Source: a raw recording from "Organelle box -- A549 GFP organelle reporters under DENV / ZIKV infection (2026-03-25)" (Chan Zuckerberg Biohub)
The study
Live A549 human lung adenocarcinoma cells, each well carrying one GFP-tagged organelle marker, were imaged in 3D every 6 h on a spinning-disk confocal under four conditions: two uninfected replicate wells, dengue virus and Zika virus. For this marker there are 17 uninfected fields, 9 dengue and 9 Zika.

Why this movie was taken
It is one uninfected control field (well B5), for comparison with infected wells; it was not chosen for any event. Left: GFP-tagged G3BP1, listed as a stress granule marker, as a maximum projection that may not span the cells' whole depth; shown reduced in size, gamma 0.7, fixed contrast, and the brightest parts can saturate. Right: label-free phase, reconstructed from brightfield, one plane. There is no nuclear, membrane or virus channel. Scale 0.353 µm per pixel. Only 4 frames, at 0, 6, 12 and 18 h after the first; filming began a few hours after virus was added to the infected wells. Cells can move, divide or detach unseen between frames. No bleaching, drift or focus correction was added. Fields of one well may overlap and are not independent replicates.

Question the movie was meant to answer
Without virus, how is G3BP1-GFP distributed in the cells, and do its distribution or the cells' shape, number or position change over 18 h?

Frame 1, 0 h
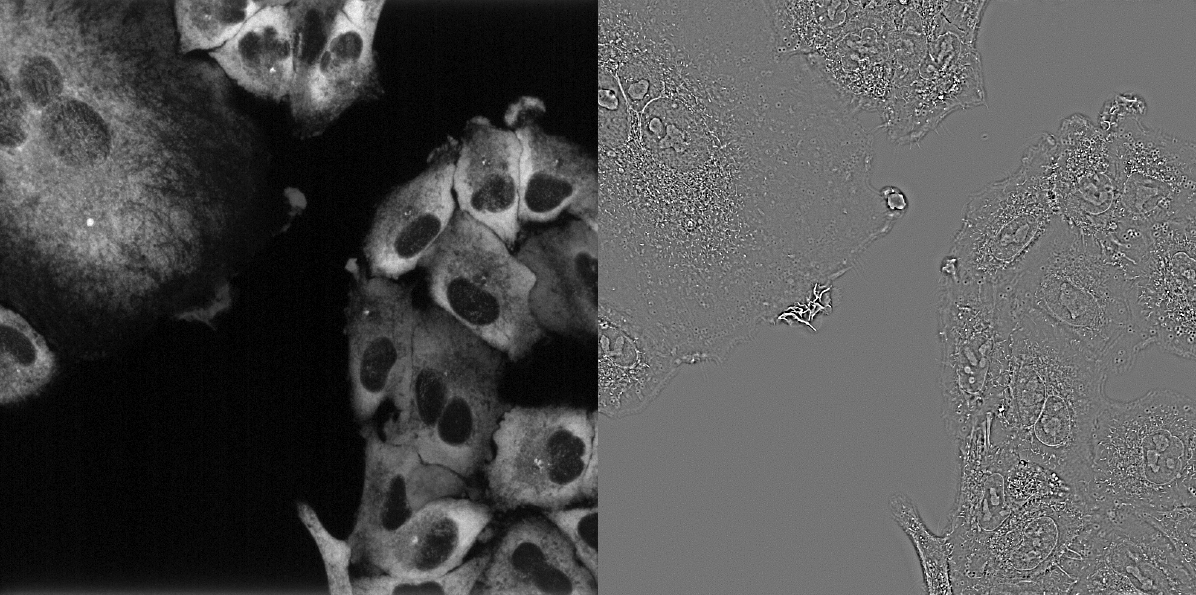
G3BP1 is an RNA-binding protein that, in unstressed cells, is mostly dispersed through the cytoplasm. From other work, when translation initiation stalls and ribosomes run off, the exposed mRNA drives G3BP1 to condense with it into stress granules. Flaviviruses can interfere with this response, so this virus-free well asks what A549 cells do on their own over 18 h.

At the start these cells look largely unstressed. G3BP1-GFP fills the cytoplasm and is mostly kept out of the nuclei, which stand out as dark ovals. A few cells carry one or several small bright specks, often near the nucleus, rather than the many scattered granules of a strong stress response. These could be small G3BP1 condensates or GFP held in lysosomes or aggregates; one marker cannot tell. Brightness differs between neighbours, probably through unequal expression or cell thickness.

Most cells sit in epithelial islands, pressed together along narrow dark borders, with ruffle-like protrusions at the free edge facing open substrate. One enormous, spread cell has at least three nuclei, suggesting failed cytokinesis or fusion. Its G3BP1 thins into a fine, streaky pattern toward the margin, probably cytosol threading between cytoskeleton and organelles in a flattening sheet.

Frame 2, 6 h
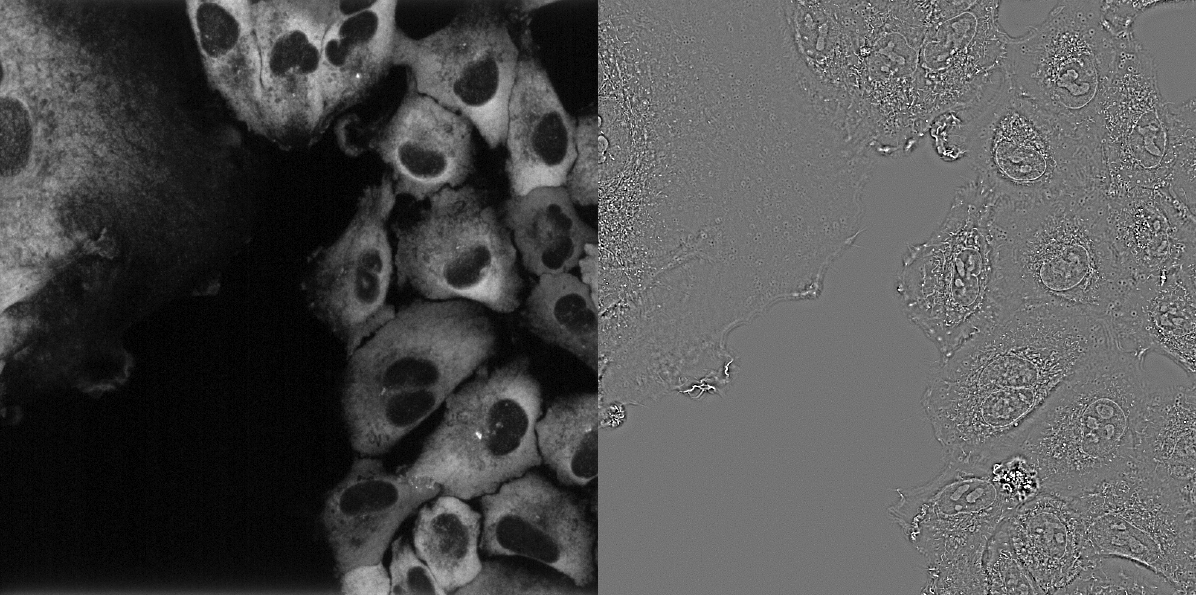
Over these six hours the cells rearranged while G3BP1 stayed dispersed. The upper and right-hand islands, separated by bare substrate at 0 h, now meet through cells lying between them, so A549 cells have probably crawled and spread into that gap. Bare substrate falls from about a third of the field to a quarter. Six hours is too long to follow most cells, so entry from outside the field or unseen division could contribute.

Inside the right-hand island, cell bodies now stand apart across G3BP1-poor seams. Phase shows textured, very thin cytoplasm across most of these seams rather than open substrate, so neighbours have probably slid apart while staying linked by flat lamellae.

G3BP1-GFP still fills the cytoplasm and spares the nuclei, including paired or lobed ones. Specks remain few; the brightest cluster sits beside one nucleus, with no field-wide granule formation, so crawling here did not require or provoke a strong stress response.

The island, more than the giant cell, narrows the space between them: its edge has moved up to about 15 µm outward, while the giant cell's facing margin lies some 7-10 µm back and its sheet advances only along part of its lower side. Just one of the giant cell's nuclei is still clearly in view, at the field edge, so its body has probably shifted away. A streaky fold crosses its sheet, perhaps the cell's own ruffle or an overlapping edge; the small neighbour seen below it at 0 h can no longer be identified.

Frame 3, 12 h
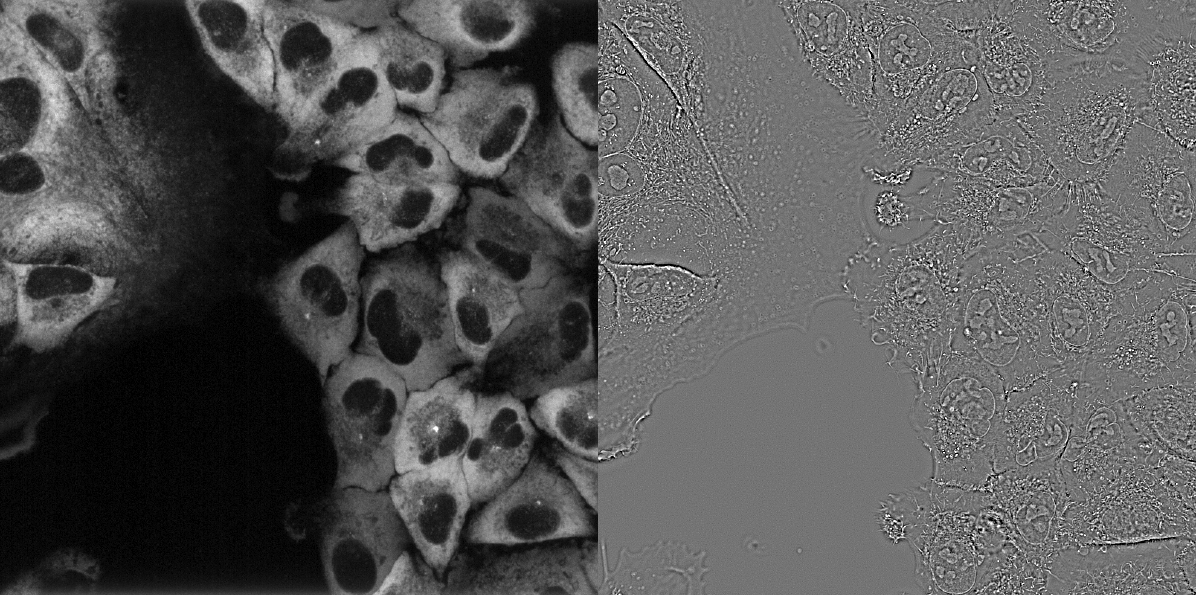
The gap is closing from both sides, with no sign of a stress response. The giant cell's thin sheet and the island edge have each advanced by up to about 20 µm and now meet across most of the upper gap in phase. A bare pocket roughly 25-30 µm across persists, into which an island cell extends a stalked, ruffling protrusion. G3BP1-GFP is faint in the sheet's leading part, as expected where little cytoplasm lies over each patch of substrate.

Three nuclei lie on the giant cell's side of the gap, but a long phase ridge runs between one and the other two. A second cell may therefore overlap or border the giant cell; a fold in one contracted cell would look similar. A small, sharply bordered cell now lies near the earlier streaky fold. It may be the neighbour seen at 0 h, on or against the sheet, though its path was not seen. Another cell pushes a ruffled lamella into the lower gap from beyond the field.

The island cells are packed more tightly, and their G3BP1-rich bodies have drawn together across many of the thin seams seen at 6 h. More cell bodies now fill this area. Crawling inward from beyond the field, division or both could explain that; close pairs of similarly bright cells might be sisters, but no mitosis was caught.

G3BP1-GFP remains diffuse and largely excluded from the nuclei, many of them lobed. Only isolated specks persist, so crowding and renewed contact did not trigger widespread granule assembly at the sampled times.

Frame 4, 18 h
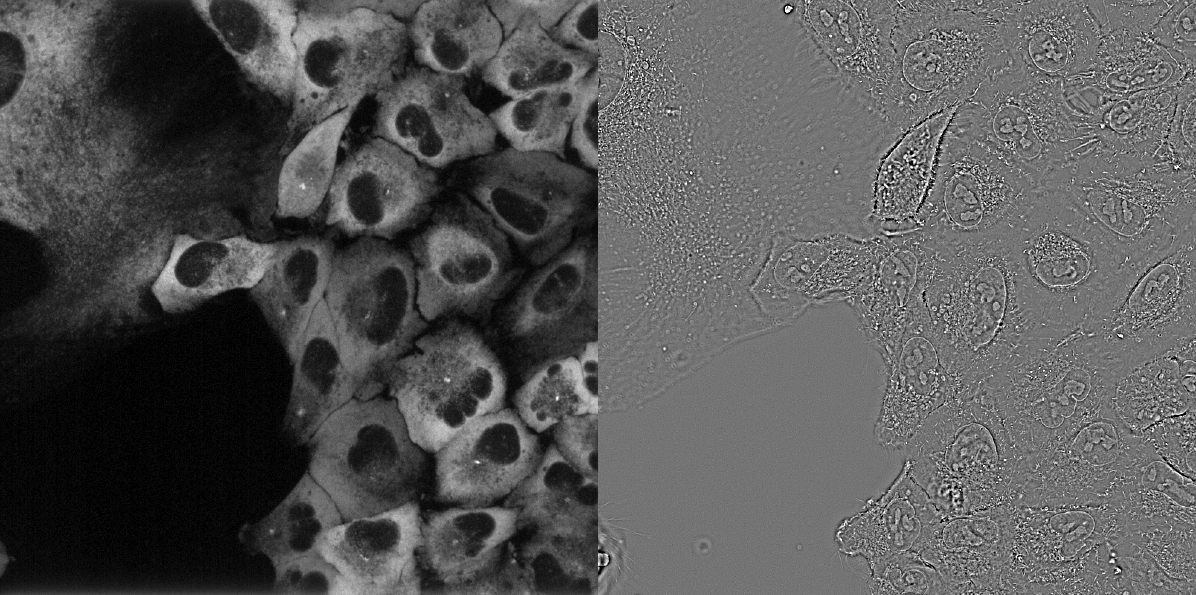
The free edge is still being remodelled, and G3BP1 remains dispersed. A compact, bright cell now bridges the giant cell and the island. It may be the small neighbour, which has left its 12 h position; that would mean crawling about 50 µm along the giant cell's margin in 6 h, or roughly 8 µm per hour. An island cell moving outward is also possible.

The giant cell has shifted too: only one nucleus clearly remains in view, at the field edge, while G3BP1-rich cytoplasm reaches farther toward the island. Phase shows its sheet continuing through the G3BP1-poor patches, so these are probably very thin cytoplasm.

The lower gap is now closing mainly from the island side, where the edge has advanced by up to about 15 µm. The giant cell's lower margin has mostly held its place and has withdrawn at the field edge, and the lamella that entered from below at 12 h has largely pulled back. With gains and losses nearly balanced, the open area shrinks only slightly.

One spindle-shaped cell has strong phase edges and little nuclear exclusion of G3BP1. It is probably thick, with cytoplasm overlying its nucleus in projection; early rounding for division or loosening is possible.

Elsewhere nuclei remain dark and specks sparse: no sampled time shows widespread stress granules in this field.

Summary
G3BP1 is a cytoplasmic RNA-binding protein. From other work, it condenses with mRNA into stress granules when mRNAs are released from polysomes (PMC10824102). In these virus-free A549 cells it stayed dispersed through the cytoplasm and largely excluded from nuclei at every sampled time, while the cells rearranged around it.

At 0 h, epithelial islands and a giant, probably multinucleate cell were separated by bare substrate. By 6 h the upper and right-hand islands had met, probably through crawling and spreading, and island cell bodies stood apart across thin, G3BP1-poor cytoplasm; the island edge advanced while the giant cell's facing margin drew back. By 12 h the island was more crowded, and its edge and the giant cell's sheet had met across most of the upper gap, leaving a small pocket. By 18 h a compact cell bridged sheet and island, while the lower gap narrowed only slightly: the island advanced, and the giant cell's margin mostly held or withdrew. Bare substrate fell from about 33% of the field to 24, 17 and 16%. The cells therefore migrated, spread and packed together without visible widespread granule assembly. Division may have contributed, but none was caught.

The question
Largely answered for this field. All four frames show G3BP1-GFP mainly diffuse and cytoplasmic, with sparse specks (about 9-12 per 10,000 µm² of cell area, a count that includes some cytoplasmic texture) and no lasting redistribution. Two other uninfected fields, one from another well, give similar values (7-13). The same count reaches 25-29 in two dengue fields by 18 h and 45-82 in one Zika field from 6 h, so a large rise would have been detected. Whether those infected-cell specks are stress granules is not shown, and a few fields cannot establish a virus effect.

Cell shape and position clearly changed: the islands join between 0 and 6 h, the giant cell's sheet reaches the island by 12 h, and a compact cell bridges them at 18 h. By eye, cells in view rise from about 20 at 0 and 6 h to 25-30 at 12 and 18 h, but division and entry from outside cannot be separated. From other work, arsenite granules form within minutes (PMC10824102), so brief episodes between frames could be missed, and no chemically stressed positive control is available.

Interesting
1. The giant cell appears to hold at least three nuclei at 0 h, and lobed or paired nuclei recur in the island; one 12 h cell has a small separate nucleus-like body. Failed cytokinesis or chromosome missegregation could explain these. Multinucleation is likely rather than certain: no membrane is labelled, and a phase ridge between nuclei on that side at 12 h suggests a second cell may overlap. Test with DNA and membrane labels and imaging every few minutes.

2. Bright specks beside nuclei recur in a few cells at all times. They could be small condensates, lysosomal GFP or aggregates; I cannot favour one. Test by co-staining poly(A) RNA, eIF3 and LAMP1, with arsenite to induce granules and cycloheximide to block their assembly.

3. At 18 h the giant cell's sheet contains G3BP1-poor patches that phase shows as continuous and whose GFP is still above bare substrate. Thin cytoplasm is likely, though local exclusion of G3BP1 or an overlapping cell is possible. Test with a free cytosolic fluorophore, a membrane dye and full-depth stacks: matching depletion of the fluorophore would support thinness.

